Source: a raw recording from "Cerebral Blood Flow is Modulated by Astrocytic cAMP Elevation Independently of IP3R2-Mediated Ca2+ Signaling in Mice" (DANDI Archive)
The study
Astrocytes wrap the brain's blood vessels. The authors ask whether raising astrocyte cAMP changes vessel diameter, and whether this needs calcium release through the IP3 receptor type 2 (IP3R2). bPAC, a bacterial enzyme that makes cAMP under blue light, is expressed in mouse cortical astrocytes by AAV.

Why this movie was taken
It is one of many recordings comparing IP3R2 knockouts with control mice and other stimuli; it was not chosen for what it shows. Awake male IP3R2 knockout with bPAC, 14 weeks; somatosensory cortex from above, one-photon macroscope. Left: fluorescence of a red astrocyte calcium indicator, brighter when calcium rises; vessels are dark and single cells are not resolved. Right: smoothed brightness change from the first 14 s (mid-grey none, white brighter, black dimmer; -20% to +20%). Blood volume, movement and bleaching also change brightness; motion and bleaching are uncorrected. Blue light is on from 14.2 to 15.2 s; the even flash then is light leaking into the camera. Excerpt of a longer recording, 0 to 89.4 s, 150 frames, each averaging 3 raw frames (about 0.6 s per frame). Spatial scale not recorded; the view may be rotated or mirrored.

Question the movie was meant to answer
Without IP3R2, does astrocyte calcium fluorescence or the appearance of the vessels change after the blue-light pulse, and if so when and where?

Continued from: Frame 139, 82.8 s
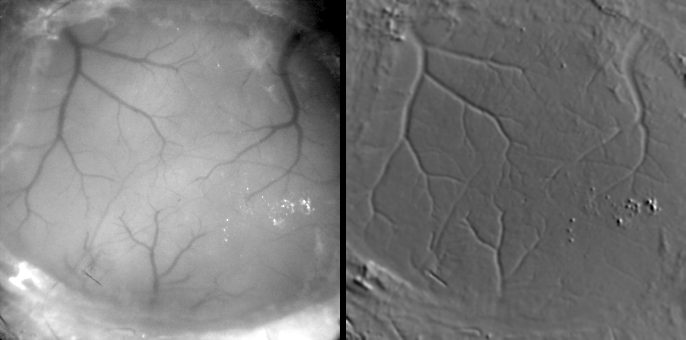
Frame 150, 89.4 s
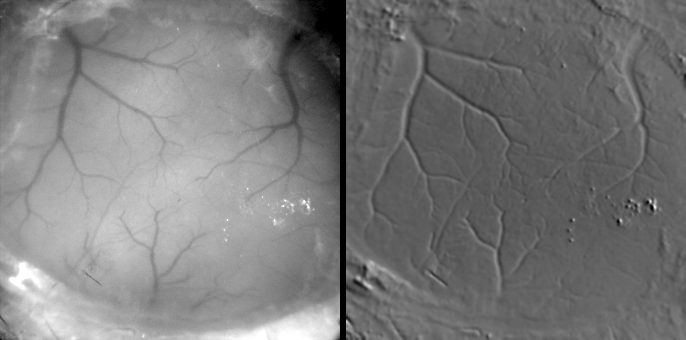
The cortex ends the excerpt still fluctuating, about 74 s after the blue light went off. Its tissue regains only about 1.5% by 84.0 s, darkens again by 85.2 s, lightens slightly near 87.0 s, and darkens once more at 88.2 to 88.8 s. It ends about 5 to 6% below the pre-pulse average, among the lowest levels of the excerpt.

The large, probably venous trunks pale at the brief crests and regain contrast as the tissue dims, while the specks keep their pairing. Changing blood content through vasomotion or arousal probably explains these swings best, with bleaching a likely part of the slow offset beneath them.

Without IP3R2, no patch or wave of astrocyte calcium became visible after the pulse. The clearest events were a diffuse early brightening of up to about 15%, too large to resemble the blood swings, and irregular later dips. A calcium rise by another route or a direct light effect could explain the first. A weak cAMP effect on tone remains possible, but the oblique vessel, possibly an arteriole, never clearly changed diameter beyond small, brief variations.

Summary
Astrocytes wrap cortical vessels with endfeet, and the cAMP that bPAC makes in them could affect calcium or vessel tone through PKA, Epac or calcium entry, even without IP3R2. Before the pulse, the cortex held nearly steady apart from weak vessel-wide swings, the largest paling at 13.2 to 13.8 s. Blue light brightened the whole window by about 15% at 14.4 s. By 15.0 s the cortex had begun to shift, giving vessels paired pale and dark edges that lasted to the end; a second small shift came near 29.4 s.

After the light went off, the tissue brightened again diffusely, peaking at 16.8 to 17.4 s, about 15% above the pre-pulse average in left and lower-central cortex but only about 3% at the far right. The trunks were darkest against the tissue at 18.6 to 19.2 s. The tissue returned to baseline by about 22 s, then fell to 5 to 6% below it by 32 to 35 s. Irregular recoveries and dips followed, with equally deep lows near 49 s and 83 to 89 s and a near-return at 66.6 to 67.2 s. Allowing for displacement, trunks gained contrast as tissue dimmed, so changing blood content is the likeliest cause of these swings, with bleaching probably adding to the offset.

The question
The movie answers this partly. Astrocyte fluorescence changed after the pulse: diffusely up around 16 to 18 s, then down by several percent from about 26 s. No calcium patch or wave appeared. The rise is too large, and its relation to vessel contrast too different, to match the blood swings, so an indicator signal probably contributes. A smaller rise, peaking at 16.2 to 17.4 s, follows the pulse in another recording of this mouse, in two other knockouts and in a wild-type bPAC mouse. It therefore does not seem to need IP3R2, but light without bPAC was not examined, so cAMP is not shown to cause it.

The vessels' appearance changed across the field by 15.0 s, but mainly through displacement. Allowing for that, trunk contrast swung by 10 to 15% and trunk widths stayed within about 5% of rest, a difference slight defocus could produce. No clear, lasting diameter change is visible in the possible arteriole. These few recordings cannot show whether cAMP altered tone, or whether IP3R2 matters.

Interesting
1. The post-light rise begins in the dark, is strongest on the left, and has nearly the same regional pattern in another recording of this mouse. It could be IP3R2-independent astrocyte calcium or a light effect on the indicator, though photoactivation of R-GECO1 would decay rather than grow (PMC3586699). I am confident it follows the pulse but unsure of its cause. Haemoglobin reflectance imaging, and light without bPAC, would help separate these.

2. Tissue dimmed repeatedly as trunks gained contrast, at uneven intervals of about 2 to 10 s. This could be vasomotion or arousal, perhaps over a slow dilation driven by cAMP or by blue light itself, which dilates arterioles in mice without light-sensitive proteins (PMC5290324). I am fairly confident that blood content contributes. Pupil and whisker tracking and many sham trials would test it; two-photon imaging would measure arteriole diameter.

3. The vessels paled before the light without narrowing, and the cortex then shifted and stayed shifted. Less blood or better-oxygenated blood could cause the paling. The mouse may already have been becoming aroused; the same pulse did not move the cortex in its other recording, so a reaction to the flash is only a guess. Behavioural video and randomised or masked light would test it.

